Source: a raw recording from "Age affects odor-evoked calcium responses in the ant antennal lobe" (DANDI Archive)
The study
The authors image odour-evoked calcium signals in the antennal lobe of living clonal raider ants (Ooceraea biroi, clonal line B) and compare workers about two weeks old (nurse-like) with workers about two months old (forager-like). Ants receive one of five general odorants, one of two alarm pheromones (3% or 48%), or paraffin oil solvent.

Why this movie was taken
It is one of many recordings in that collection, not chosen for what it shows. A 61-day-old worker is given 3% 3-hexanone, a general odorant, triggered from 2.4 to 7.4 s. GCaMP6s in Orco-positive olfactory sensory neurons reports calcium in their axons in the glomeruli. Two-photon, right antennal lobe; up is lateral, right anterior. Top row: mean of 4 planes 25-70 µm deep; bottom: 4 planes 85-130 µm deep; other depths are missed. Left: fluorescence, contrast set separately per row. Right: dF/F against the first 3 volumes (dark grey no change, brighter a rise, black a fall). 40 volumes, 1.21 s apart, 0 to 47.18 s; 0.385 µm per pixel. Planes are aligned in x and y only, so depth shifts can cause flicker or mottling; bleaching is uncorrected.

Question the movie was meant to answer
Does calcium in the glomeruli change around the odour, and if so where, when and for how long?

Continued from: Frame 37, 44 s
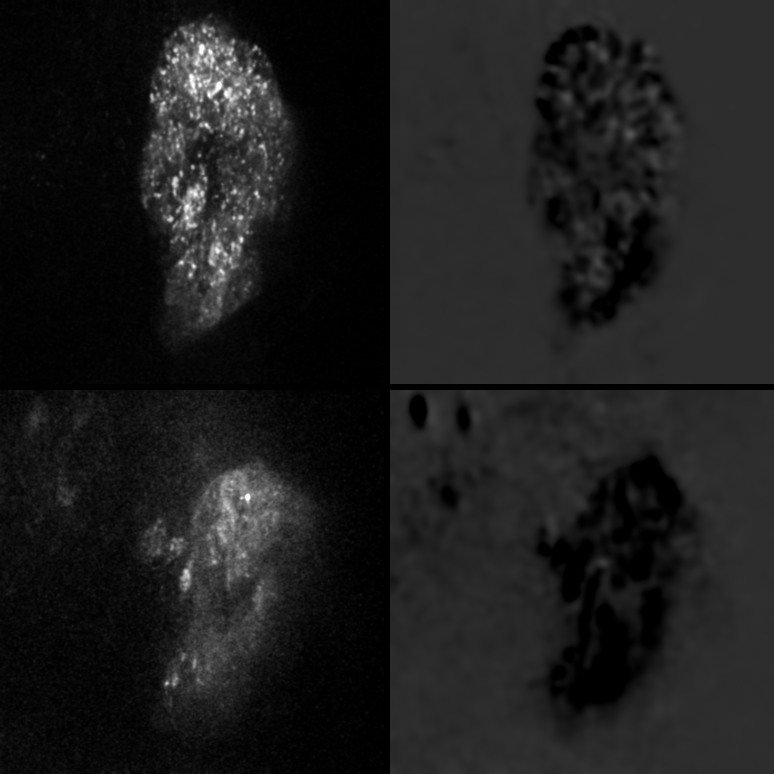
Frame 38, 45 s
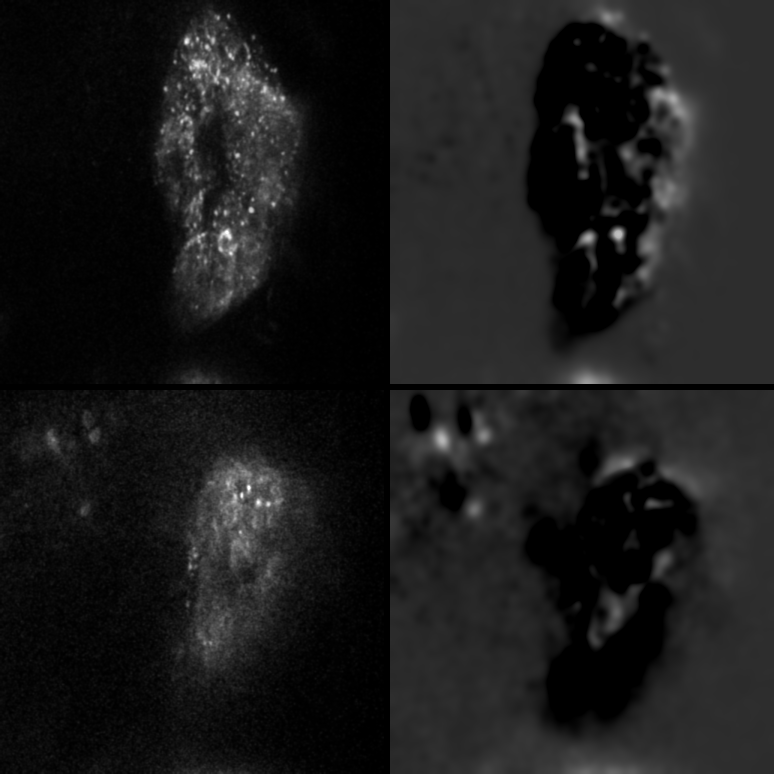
The brain lurches a third time, so the sensory terminals lose the approximate baseline match that the shallow lobe had just regained. Distant structures reappear anterior and medial to their baseline positions, the cluster posterior to the deep lobe vanishes and the deep medial end dims. The shallow lobe's outline moves anteriorly and its medial tip retracts laterally, as signal again enters from beyond it at both depths. The lobe takes up almost the same pose as at 41 s, while the distant structures return to where they went at 36 s, so the lurches are similar but not identical. Onsets at about 36, 41 and 45 s suggest recurrent muscle contraction in the live ant, though no muscle is visible and three events do not establish a rhythm.

Near-total darkening with a bright anterior margin therefore reflects displaced tissue, not inhibition or a new odour response. In the shallow planes, a broad rounded outline and a small bright ring, both probably glomerular, come into focus near the medial end. The two brightest dF/F spots there coincide with these borders, so refocused terminals explain them better than calcium entry. The deep response's end remains unreadable.

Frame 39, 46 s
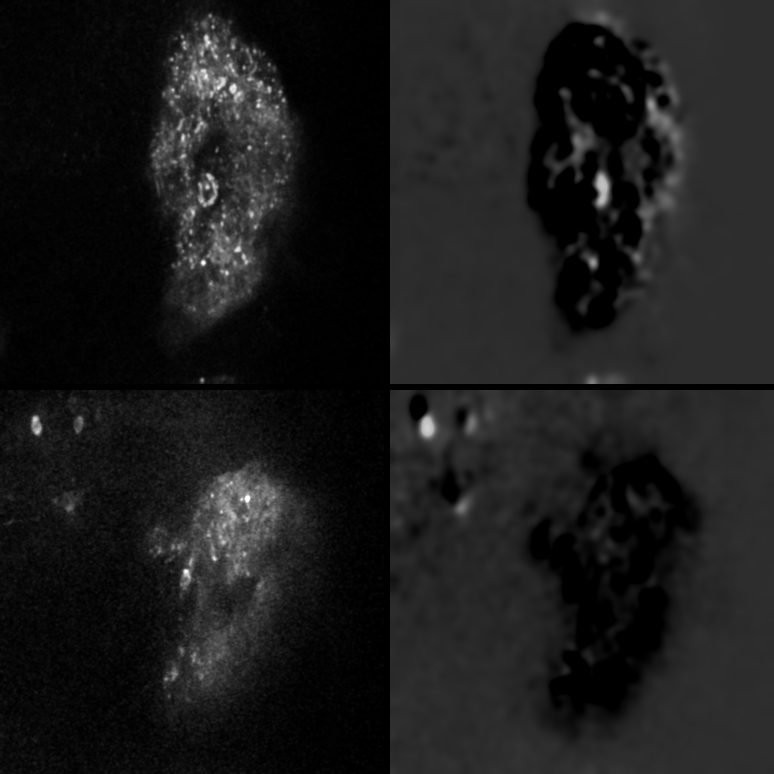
The brain rebounds partly from its third lurch within one volume, closely repeating the recoil at 42 s, so the sensory terminals remain off their baseline position. Distant structures move back posteriorly and laterally but stay offset medially, while the cluster posterior to the deep lobe and some deep medial signal return. Signal beyond the medial tip shrinks in the shallow planes and is lost from the deep ones. Recurring contraction and relaxation remains the likeliest cause, though no muscle is visible.

The shallow ring beside the dark core, probably a glomerular outline, reappears with its matching bright dF/F streak, as it did after the earlier lurches. Reappearance with tissue position, rather than odour timing, argues for refocused terminals over calcium entry. The two medial spots seen at 45 s fade or shift, and the deep anterior rim vanishes, as displaced tissue would.

Widespread darkening is still not evidence of inhibition. No odour patch is recognisable, but the deep response's end remains unreadable.

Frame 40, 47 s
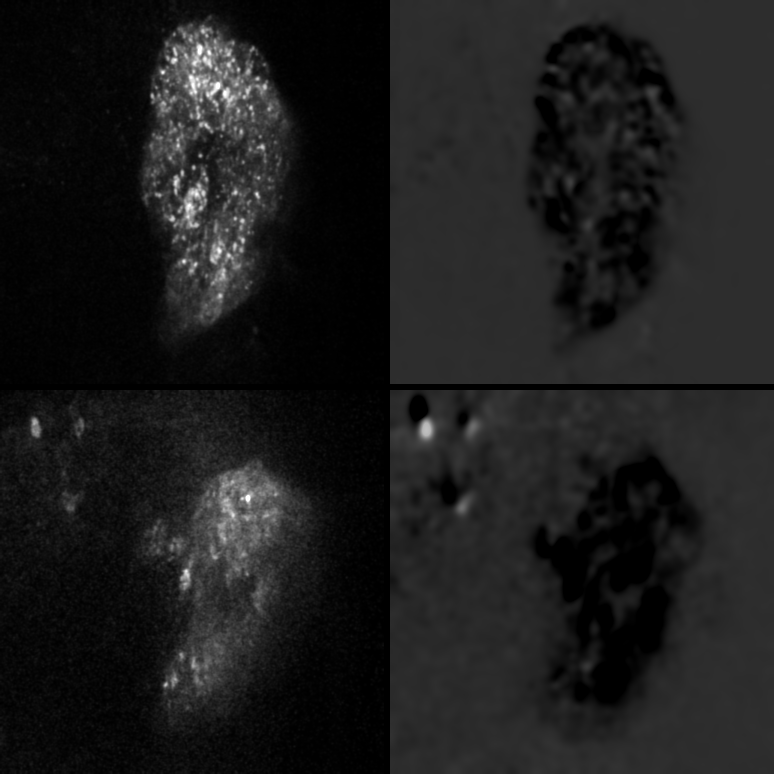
The shallow lobe springs most of the way back from its third lurch within one volume, while the deep lobe stays displaced, the same uneven recovery as at 44 s. In the shallow planes, speckled axon terminals replace the ring beside the dark core. The matching bright dF/F streak, the anterior rim and the signal beyond the medial tip all vanish, which confirms that these were displaced tissue. The shallow lobe ends about 16% below baseline, a little lower than at 40 and 44 s, which probably reflects a small offset, although bleaching could contribute. The deep distant structures stay offset medially, and the deep lobe remains about 27% low.

The shallow posterior odour patch is absent, as in the near-baseline views at 40 and 44 s. The deep response's end was never readable here. Overall, the recording supports a sparse sensory calcium response in a few probable deep glomeruli, starting by 5 s and fading to half its peak about 10 s after the trigger ended. A second 3-hexanone trial in this ant lights the same three deep sites and an ethanol trial does not, so odour probably caused it. The shallow posterior patch does not recur, so it may have been a focus effect.

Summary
Orco-positive sensory neurons carry odour signals from the antenna to glomeruli in this antennal lobe, where calcium entering their axon terminals drives transmitter release. At 0 s, before the odour, the terminals show mostly flat dF/F. By 5 s two deep anterior patches brighten, and by 7 s a smaller deep one behind the lateral patch joins them. The lateral patch peaks nearly 60% above baseline. This fits 3-hexanone engaging only a few receptor types. A shallow posterior patch also appears at 6 s, less securely. The deep sites outlast the trigger's end at 7.4 s, then fade unevenly: the lateral patch is at half its peak by about 17 s and near baseline at 28 s. The medial and small patches brighten again at 28-29 s, probably through a depth shift, and are faint remnants by 35 s.

Abrupt brain movements at about 36, 41 and 45 s then darken nearly everything. The shallow terminals return to within about 9-16% of baseline at 40, 44 and 47 s, so that darkening was mainly displacement, not inhibition. Muscle contraction is the probable cause.

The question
Yes, with limits on duration. Calcium rises in sensory terminals at three deep sites, starting about 2.4 s after the trigger. The lateral anterior patch is the strongest case: it has the largest rise, and its decay does not simply mirror the movement at the lobe's lateral tip. A second 3-hexanone trial in this ant raises the same three sites, again with the lateral one at half its peak by about 17 s, while an ethanol trial leaves them near baseline. Two other ants given 3% 3-hexanone also show an anterior deep site brightening at 5 s and fading over tens of seconds. So odour is the probable cause, although no solvent trial was compared. The shallow posterior patch is doubtful, because it does not recur in the repeat trial. The deep offset is unreadable after 35 s, and depth shifts blur it from 28 s.

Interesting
1. The deep response long outlasts the trigger. Receptor neurons may keep firing, or odour may linger at the antenna. In another ant given 48% 3-hexanone the response is far broader and still raised at 47 s, which fits either. Fly receptor axons can also respond beyond odour offset (PMC5960692). Confidence is high that the signal persists for about 10 s and low on why. Measuring odour at the antenna and recording sensilla would separate these.

2. The lateral deep patch has a bright rim and dark core from about 8 s, and rings appear in resting fluorescence at 22 and 36 s. Sensory terminals may form a glomerular shell, as in honeybees. Confidence is moderate for the anatomy and low for rim-restricted calcium. Axon and synapse staining, plus fast imaging of one glomerulus in depth, would test both.

3. The brain lurches at about 36, 41 and 45 s, and the shallow lobe recovers more fully than the deep lobe at 44 and 47 s. A similar lurch occurs once, at 28 s, in this ant's ethanol trial, and none as large in the repeat 3-hexanone trial, so there is no sign of a link to this odour. Repeated antennal, mouthpart or gut muscle contractions could deform the brain, though sequential plane acquisition might exaggerate the difference. Confidence is high for movement and low for cause. Filming the ant and recording muscle activity would test this.

